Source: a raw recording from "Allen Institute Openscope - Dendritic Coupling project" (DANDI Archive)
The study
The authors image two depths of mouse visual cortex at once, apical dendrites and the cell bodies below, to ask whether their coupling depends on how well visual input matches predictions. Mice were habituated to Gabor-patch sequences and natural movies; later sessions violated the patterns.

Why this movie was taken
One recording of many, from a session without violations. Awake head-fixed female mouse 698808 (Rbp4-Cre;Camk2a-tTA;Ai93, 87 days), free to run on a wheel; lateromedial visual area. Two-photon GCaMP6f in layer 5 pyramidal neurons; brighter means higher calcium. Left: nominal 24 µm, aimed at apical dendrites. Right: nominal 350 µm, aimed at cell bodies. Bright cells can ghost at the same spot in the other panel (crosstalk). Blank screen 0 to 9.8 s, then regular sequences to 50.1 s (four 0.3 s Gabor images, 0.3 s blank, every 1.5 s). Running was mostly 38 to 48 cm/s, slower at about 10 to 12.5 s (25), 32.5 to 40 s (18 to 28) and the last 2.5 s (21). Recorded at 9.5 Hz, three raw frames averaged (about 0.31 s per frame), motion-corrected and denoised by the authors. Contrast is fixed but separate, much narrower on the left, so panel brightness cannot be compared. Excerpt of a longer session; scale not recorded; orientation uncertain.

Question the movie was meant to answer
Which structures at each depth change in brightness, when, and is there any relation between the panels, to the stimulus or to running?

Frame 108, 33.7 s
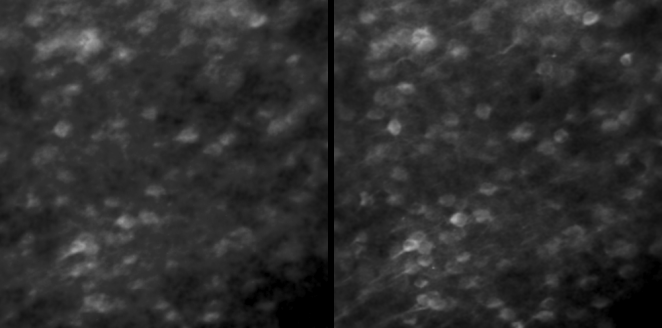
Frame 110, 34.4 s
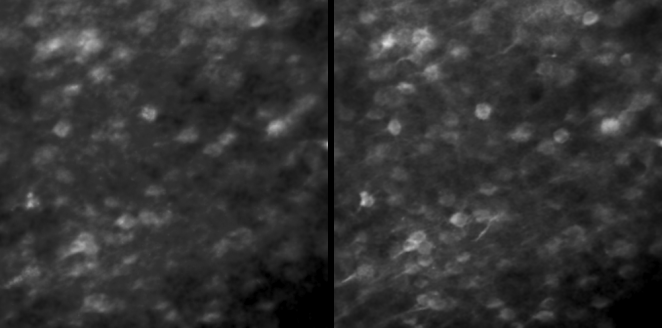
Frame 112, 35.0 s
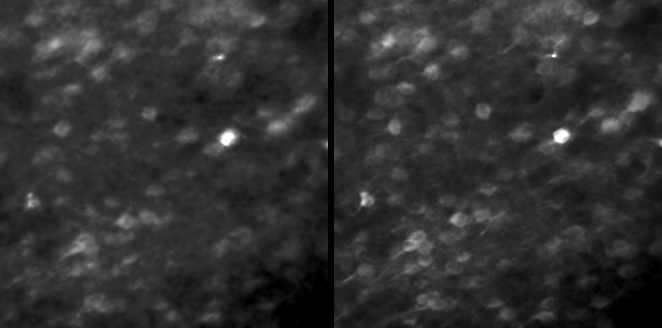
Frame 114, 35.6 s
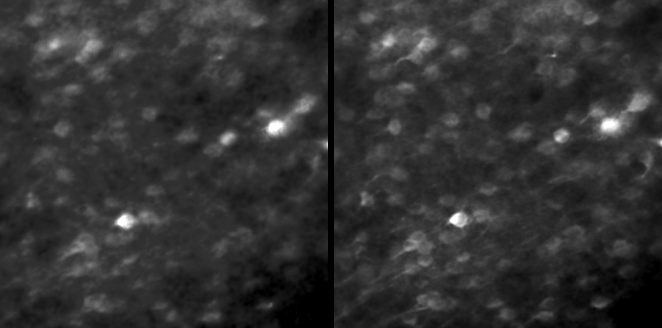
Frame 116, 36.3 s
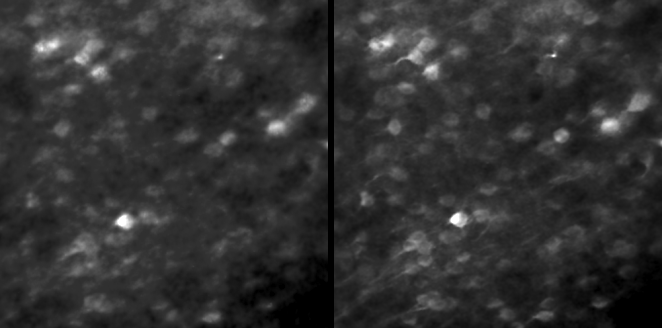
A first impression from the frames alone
The active set of layer 5 cells changes near 33.8 s and does not revert when fast running returns. Before 33.8 s one diamond-shaped soma and a few edge cells dominate. Afterwards that soma shows only one strong event in the sampled frames (36.9 to 37.2 s), and different cells take over, including an upper-cluster soma close to, but distinct from, one that flared at 12.6 and 25.5 s. Fast running resumes near 40 s, yet the new set persists to 50.1 s. A switch that outlasts its apparent trigger suggests a lasting network or attentional state, or representational drift on a scale of seconds, rather than a direct readout of speed. An axial step is the main alternative.

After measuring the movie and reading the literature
Cells recruited at a slow-down mostly stay active
As one running mouse slowed down, 18 of 79 measured spots in the deep layer of its visual cortex became active together and most began to follow the repeating pictures, and 10 to 13 of them were still raised after the mouse partly sped up again, although the cause is untested.

First, what cannot be shown. The cause needs eye position, pupil, a fine running trace and further slow-downs; none is in this excerpt, and no other movie opened contains running. This is one transition in one mouse.

The recruitment is seen. Near 34 s, 18 of 79 spots in the deep plane rise together; none of 200 circularly shifted versions gave as large a common step. Of these 18, 10 to 13 are still raised in each later window, and 8 to 10 keep over half their slow-bout level. It is not a swap: a common fall involves 5 spots, within chance. Nor does all of it persist, since the field-wide background returns near 40 s. Speed afterwards, 34-39 and then 21 cm/s, never regained the earlier 41-48, so 'fast running returns' overstates it.

A post hoc measurement changes the reading. The same Gabor sequence ran from 9.8 s, but at 10-33.3 s only 2 of 18 set spots follow its 1.5 s period, within chance. At 34.3-50.2 s 16 of 18 do, and 10 of 18 at 41-50.2 s, against at most 6 and 5 at other frequencies. Locking also spreads to 37 of 61 other spots, or 19 of 61 without local background. Against this, whole-image locking is not significant after 41.3 s (p=0.32), and the blank screen period gives p=0.02 with no sequence present, so the cycle test has loose specificity in short windows.

I favour a change in behavioural or visual state, with a gaze shift as an equally simple form. The link to slowing itself is weak: the earlier slowing engages 8 of 18 spots, but a window without slowing reaches 7 of 18. Other movies show common steps without running changes in two of five, so coincidence remains possible. Direct speed readout fits poorly (0.00 at 41 cm/s before, 0.59 at 39 after) but a lag or threshold is not excluded.

Could processing do it? Contrast is fixed, no bleaching correction was made, three-frame averaging samples the 1.5 s cycle nearly five times, and spots start at different times, so neither averaging nor display explains a step. The authors' denoising may smear its timing. Excerpting matters more: 50 s cannot show whether the earlier set returns. A plane change is unlikely, as resting structure correlates 0.975 across the step but 0.70 with other planes and days of the same mouse; a step of a few micrometres remains possible.

Running tuning of either sign in LM layer 5 is published (PMC8967903). What is left is persistence with sequence locking, once.

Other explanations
1. Gaze shift or eyelid change near 33.8 s bringing Gabor patches onto these cells' receptive fields (about 30%, a form of the account above). For: abrupt onset, locking and persistence. Against: background rise that follows the slow bout. Cannot be run without eye video.
2. Ordinary multi-second turnover coinciding with slowing (about 20%). For: common steps above chance in 2 of 5 other movies with no running change, and a large downward one in 4442. Against: largest upward step here, plus locking.
3. Direct speed readout with a steep threshold or lag (about 15%). Against: set activity 0.00 at 41 cm/s before and 0.59 at 39 after; 0.02 in the earlier 25 cm/s bin; 0.46 at 21 cm/s at the end. Speed is known only as 2.5 s means and never regained 41-48.
4. Axial step (about 4%). Resting fine structure before against after correlates 0.975; best-aligned images of the same mouse on other days, 20-26 um shallower, give 0.70, so the measure does detect a plane change, though day and alignment also differ. Losses sit in tiles with newly active cells; cell (275,125) is visible in place before; shift under 0.05 px. A step of a few micrometres is not excluded; blur barely moved the score.
5. Drift over seconds: under 5%.
6. Processing artefact: under 3%, see report.

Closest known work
Nearest: PMC8967903 (opened, passages): Allen data including LM and layer 5; cells positively, negatively and non-monotonically tuned to running, average sign varying by area. Same: LM cells whose activity is higher at lower speed. Left as new: persistence after a slow bout and onset of sequence locking, one instance, unreplicated.
PMC9512619 (opened, passages): a fidget yields phasic, sustained 'active' and depressed cells across visual areas. Same: sustained subset after behaviour. Differs: fidgets, no interaction with visual responses.
PMC12021030 (opened, passages): visual encoding cycles with arousal over seconds in stationary mice, stays high in running. Same: state gating. Differs: spikes; opposite direction.
PMC6974354 (opened, passages): V1 layer 5 activity increased by locomotion; opposite sign, other area.
PMC11281783 (abstract opening only): cholinergic locomotion signal, layer 5 enhancement; opposite direction.
PMC7318612 (abstract only): z-motion artefacts.

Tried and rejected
Tests that could not be run: gaze and pupil at 33.8 s, fine running trace, other slow-downs in the session, z-stack. Rejected: swap of sets (5 of 79 down, p=0.985); boundary due to the diamond soma alone (survives its removal); lateral motion and large axial step; independent dendritic signal on the left (12 of 12 structures correlate 0.90-0.99 with the right, a check, so treated as ghost). Weakened on recheck: resemblance to the earlier slowing (8 of 18 against 7 of 18 elsewhere); claim that stationary movies lock (2 of 4 by spectrum, 1 of 4 by permutation); locking of the whole image after 41.3 s (p=0.32); specificity of the cycle test (blank p=0.02).

